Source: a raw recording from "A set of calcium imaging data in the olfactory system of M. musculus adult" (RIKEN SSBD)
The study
In vivo two-photon GCaMP imaging of sensory neurons, their axon terminals in glomeruli, and mitral/tufted cells, comparing activity during nasal airflow and during odors at several dilutions.

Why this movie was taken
It is one trial of many in an odor series, not chosen for what it shows, and may be uneventful. A living, tracheotomized adult mouse expresses GCaMP3 in mitral/tufted cells (dendrites in glomeruli, inferred). The odor is 'Hex' (hexanoic acid or hexanal) 1:100, read from the file label, for 12 s; onset near 55 s is inferred from other trials and not confirmed here. Artificial sniffing, one cycle per 0.6 s (inferred). Both panels show the same 302 x 24 µm strip, 0.66 µm per pixel. Top, gray: fluorescence, lightly smoothed. Bottom: dF/F against the mean of 48-53 s, 4 µm blur: black no change, red +30%, yellow +80%, white +150% or more, blue -25%, cyan -50%. 302 frames, 0.093 s apart, each the mean of 3 scans, 48.0-75.9 s of an 81 s recording. No motion or bleaching correction; detector offset not subtracted. No structures are labelled.

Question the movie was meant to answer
Does fluorescence in this strip change around the odor period or with the sniff cycle, and if so where and when?

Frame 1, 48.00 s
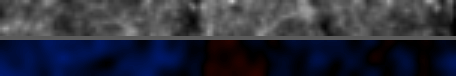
Mitral and tufted cells, the output neurons of the olfactory bulb, are being filmed here, probably where their apical dendrites branch inside glomeruli. In the mouse, sensory axons carrying one receptor type converge on each glomerulus and release glutamate onto these tufts, while periglomerular and short-axon cells restrain them. Depolarization and spikes let calcium into the dendrites and GCaMP3 brightens; its decay takes a few hundred milliseconds (about 220-245 ms in beating heart cells [PMC4630588]), which blurs activity at a 0.6 s sniff cycle. Airflow alone can drive this pathway, since many sensory neurons also respond to pressure changes in the nose [PMC8007577], so the trial asks what hexanal or hexanoic acid adds to, or removes from, an airflow-paced rhythm.

The tissue is now in its pre-odor state. Resting GCaMP3 shows a dense mesh of fine processes, interrupted by dark gaps that may be vessels or unlabelled cells. The 125 µm domain on one side of the most prominent gap sits about 6% below its 48-53 s mean, together along its whole length, so its tufts may be between bursts. Just beyond the gap, a 40 µm stretch sits only about 2% above its mean, too little in one frame to mark a responding glomerulus.

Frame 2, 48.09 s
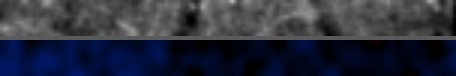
The mitral and tufted dendrites remain in the pre-odor state, and no calcium event stands out over this 93 ms. The 40 µm stretch beyond the prominent gap moves from about 2% above its mean to about 2% below it. Calcium that had really filled those tufts should have taken a few hundred milliseconds to leave GCaMP3, so this small reversal is most simply noise. The tissue shows no measurable sideways shift, so movement is not needed to explain it.

The 125 µm domain on the other side of the gap stays about 6% below its mean in both frames, along its whole length. A low that persists and is shared this widely is more likely biological than the flicker beyond the gap. It could be a trough of an airflow rhythm or slow drift, and only a return at about 0.6 s would favour the former.

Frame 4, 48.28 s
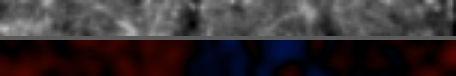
The mitral and tufted dendrites of the 125 µm domain are probably gaining calcium together, as expected if a puff of nasal airflow has excited their sensory axons. Averaged over the domain, GCaMP3 climbs from about 6% below its 48-53 s mean, through a patchy near-zero state, to about 4% above it in 190 ms. That is a plausible rise time for this indicator, and too quick for the slow drift considered earlier.

The rise stops near the gap. The roughly 40 µm stretch beyond it and the adjoining neuropil stay about 2% below their mean, while the far end rises weakly. A shared change in illumination would not respect that border, so the two sides probably belong to different glomeruli with different input, inhibition or sniff phase. An oblique process brightens without moving sideways, which either calcium or a small focus shift could produce. A fall and renewed rise at 0.6 s would favour airflow pacing.

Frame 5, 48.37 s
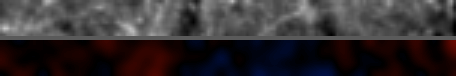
The mitral and tufted dendrites of the 125 µm domain hold their shared rise. Averaged across the domain, GCaMP3 is about 3% above its mean, against 4% one frame earlier, so calcium is near its peak and has barely begun to leave. So small a decline over 93 ms fits the indicator's decay of a few hundred milliseconds.

The part beside the gap is a little brighter (about 5%) than the rest (about 2%). Its tufts might clear calcium slightly later, but this difference is close to frame-to-frame flicker and rests on one frame. Beyond the gap the neuropil remains about 2% below its mean. The two sides therefore still differ, which favours separate glomeruli, though no sniff cycle is yet complete.

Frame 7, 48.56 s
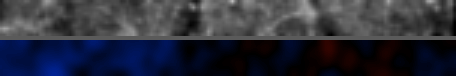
The mitral and tufted dendrites of the 125 µm domain are probably losing calcium together, as expected in the pause between airflow pulses, when sensory axons release less glutamate. GCaMP3 there slides over 190 ms from about 3% above its mean, through a mixed state, to about 7% below it. The part beside the gap is slightly behind in this one cycle, then joins the dip. Beyond the gap, the neuropil stays near its mean, with only small flickers.

This side was also low at 48.00-48.09 s and high near 48.28 s, so one low-high-low sequence now fits the inferred 0.6 s sniff. The fall takes about 280 ms from its peak, a pace GCaMP3 can follow. The one-sidedness suggests glomeruli with different airflow drive. Breathing-linked focus shifts could still dim this side, although its processes do not move sideways; one cycle cannot establish a rhythm.

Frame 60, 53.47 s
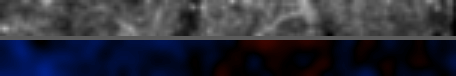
The mitral and tufted dendrites of the 125 µm domain fill with calcium and clear it once per nasal airflow pulse, and this pre-odor rhythm has stayed regular for five seconds. Each cycle lasts 0.60 s, matching the inferred sniff, and swings GCaMP3 by about 14 points from trough to peak. In the latest cycle it climbs from about 4% below the mean to about 6% above it in roughly 280 ms, then drops to about 6% below.

This recurrence supports airflow-paced glutamate release from sensory axons and weakens noise or drift. The neuropil beyond the gap swings at the same period but only by about 2 points, and lags the 125 µm domain, by about 200 ms just past the gap and 80 ms farther on. Light leaking from the stronger domain would not lag, so these are probably other glomeruli with weaker or later airflow drive, or stronger inhibition. The gap and branched process stay put, which argues against large displacement; because the mouse breathes through a tracheotomy, lung movement need not follow nasal airflow, but a local focus shift is not excluded.

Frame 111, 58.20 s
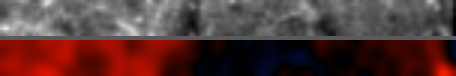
Odor input has now reached this strip, and the domains respond in sequence. An oblique process at the far end is first: from about 55.9 s its GCaMP3 climbs from baseline to about 25% above it within roughly 300 ms, in part before the 125 µm domain leaves its trough. The 125 µm domain then builds over about four sniffs, peaking at 12, 22, 31 and 33% from 56.2 to 58.0 s, as added sensory glutamate release sums with the airflow drive. The onset therefore falls nearer 56 than the inferred 55 s.

Its rhythm continues, now from about 12% to 33%. The floor has risen by almost 20 points while the swing has grown by roughly half, to about 20 points. Incomplete calcium clearance between stronger bursts could lift the floor this way, as could sustained depolarization.

The increase stops at the gap, and the next zone stays within about 1% of baseline, as expected if its glomerulus lacks receptors for this odor or its excitation is cancelled by inhibition. Past a second gap, the far neuropil rises by only about 5-8%. No sideways jump of tissue accompanies the onset, so calcium explains the far-end step better than movement.

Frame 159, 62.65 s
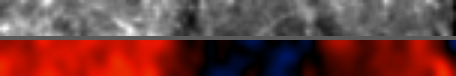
The mitral and tufted dendrites in the 125 µm domain are holding their response about seven seconds after onset, with no clear adaptation or further build-up. GCaMP3 falls to roughly 12% above the pre-odor mean between pulses and peaks near 33%, taking about 280 ms to decline and 200-300 ms to recover, with the steepest part within one 93 ms frame. Sensory glutamate release and local inhibition have probably settled into balance, with each sniff recruiting a similar burst.

Past the silent zone, which spans about 80 µm between two dark gaps, the far neuropil is slowly gaining calcium, from about 5-8% near 58 s to about 7-15% now. It pulses with the sniff too, by under half the swing of the 125 µm domain, as a weaker but growing odor input to another glomerulus might produce. The tissue has crept sideways by well under 1 µm over these seconds, which could alter fine processes and edges but not lift a broad domain.

The zone between stays within 1-2% of baseline: unresponsive, or with excitation and inhibition balanced.

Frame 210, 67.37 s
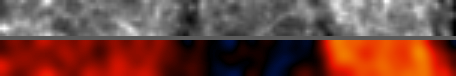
The mitral and tufted dendrites past the silent zone have joined the response late and now exceed the 125 µm domain. Across about 70 µm, mean GCaMP3 passes 15% near 63.4 s and, sniff by sniff, reaches 32-51% above the pre-odor mean. Resting processes brighten together up to the adjoining dark gap, so calcium explains this better than a slow shift.

A slow build-up of sensory drive or a loosening of inhibition could recruit this glomerulus, probably a different one. In other mice, hexanoic acid can evoke a slowly growing glutamate signal on these dendrites [PMC8059884], which makes the input a good candidate. The rise comes while the odor should still be present, so it is not an off-rebound.

Calcium here swings by about 14 points per sniff, falling over about 280 ms and recovering more gradually. On average it leads the 125 µm domain by about 100 ms, whereas its faint pre-odor swing trailed by about 80 ms, so odor has probably moved its firing earlier in the sniff. The 125 µm domain still swings between about 10% and 35%, so its response has not ended, while the zone between stays near baseline.

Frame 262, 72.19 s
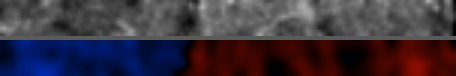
Odor has ended, and each domain marks its end differently. In the far glomerulus, GCaMP3 surges from 34% above the pre-odor mean at 67.84 s to about 80% by 68.3 s, far more than one sniff adds, then stays high with an irregular swing. It drops by half near 69.8 s and reaches about 10% by 71.2 s. The surge begins 12 s after the first odor response, the expected exposure length, so it is probably an off-response: inhibition lifting, or sensory terminals recovering from suppressed release, are possible causes.

At 68.2-68.4 s the formerly silent zone brightens within about 200 ms by some 10%, as if released from inhibition, and stays raised by 4-15% with its own sniff swing. No sideways jump accompanies this, and the far glomerulus's light cannot have spread here, because the zone brightens well away from it.

The 125 µm domain declines from 68.2 s over about four sniffs and overshoots its starting level, now cycling between about 2% and 10% below the mean, with a swing little over half of that before odor. Adapted sensory neurons, lingering inhibition or hyperpolarization could all lower calcium this way.

The far domain's phase lead also ends with odor.

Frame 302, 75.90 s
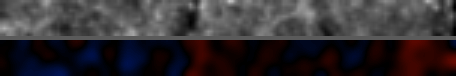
The mitral and tufted dendrites of the 125 µm domain keep following the nasal airflow, now without odor, but around a lower calcium level than before it. In the last cycle GCaMP3 falls from about 1% above the pre-odor mean to about 9% below it over roughly 280 ms, then climbs back to 2% below in 190 ms. Averaged over several sniffs, the level stays 5-6% below the mean and the swing stays near 8 points, against 14 before odor, so recovery has not clearly begun. Lingering inhibition or adapted sensory neurons could hold calcium down. This domain was not dimming before odor, which argues against steady bleaching.

Across the gap, the formerly silent zone fades from about 7-10% toward 2-5% above its mean. It tends to be highest as the 125 µm domain falls, trailing it by about 200 ms, much as its faint pre-odor swing did. Lateral inhibition could produce such timing, but so could a later airflow input, and the swing is only about 2-3 points.

Most of the far glomerulus is back within about 2% of baseline, with only a strip near its outer edge still about 8% up. The domains thus differ in both odor response and airflow drive.

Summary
Mitral and tufted cells collect glutamate from sensory axons in their glomerular tufts; GCaMP3 reports the resulting calcium. Three domains and a far-end process behaved differently here. At about 125, 80 and 70 µm wide along this strip, against a median mouse glomerulus of 78 µm effective diameter [PMC12686850], the domains could each be one glomerulus, or the first could be more than one.

Before odor, calcium in the 125 µm domain rose and fell by about 7% around its mean every 0.60 s. The zone across the prominent gap swung only about 2 points, some 200 ms later.

Near 56 s the far-end process stepped up within about 300 ms. The 125 µm domain followed over about four sniffs, then cycled steadily between about 12% and 33% until 68 s. The far domain built up slowly, passing 15% near 63.4 s and reaching 32-51% by 67 s, while the zone between stayed at baseline.

About 12 s after onset, the far domain surged from 34% to 80% (67.8-68.3 s) and the silent zone rose by about 10% (68.2-68.4 s), just as the 125 µm domain began to fall. The far domain was largely back by 71 s. The 125 µm domain sank to about 5% below its starting level and had not recovered by 75.9 s.

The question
Yes for both. Odor onset near 56 s and offset near 68 s, inferred from the signals, change fluorescence in the far-end process, the 125 µm domain and the far domain; the middle zone changes only at offset. The same sequence recurs in three other trials, with onset between 55.1 and 55.4 s. No sideways tissue jump accompanies either step, so movement is an unlikely cause, though focus was not measured directly. Sniff-period modulation is clear in the 125 µm domain throughout, in the far end, and in the far domain during odor. No airflow trace confirms absolute phase.

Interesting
1. The far end responds at once, the adjoining far domain builds over seconds and then surges when odor stops. The build-up could be growing sensory input, as glutamate imaging has shown for hexanoic acid in some glomeruli [PMC8059884], or fading inhibition; the surge could be release from inhibition or from suppressed sensory output. The timing is sure, the cause a guess. Imaging sensory terminals alongside these dendrites, with and without GABA receptor blockers, would separate them.

2. Odor changes when the far domain is active in the sniff: its weak pre-odor swing trails the 125 µm domain by about 80 ms, and its odor swing leads by about 100 ms, advancing as the response grows. The 125 µm domain itself shifts by only about 10-30 ms. The direction recurs in the other trials. An airflow trace and a faster indicator would test whether spikes move too.

3. After odor, the 125 µm domain falls below its starting level with sniff swings cut from 14 to 8 points, while the silent zone stays raised. Sensory adaptation, known to reduce later glomerular responses [PMC4585128], or lingering inhibition could explain the first, release from inhibition the second. Neither domain was steadily bleaching before odor. Blank trials, longer recording and terminal imaging would test this.

4. Odor lifts the floor of calcium in the 125 µm domain by almost 20 points but its swing by only about 7. Sustained depolarization or incomplete clearance could do this; slower sniffing should let the floor drop if clearance is limiting, and voltage imaging would test depolarization.

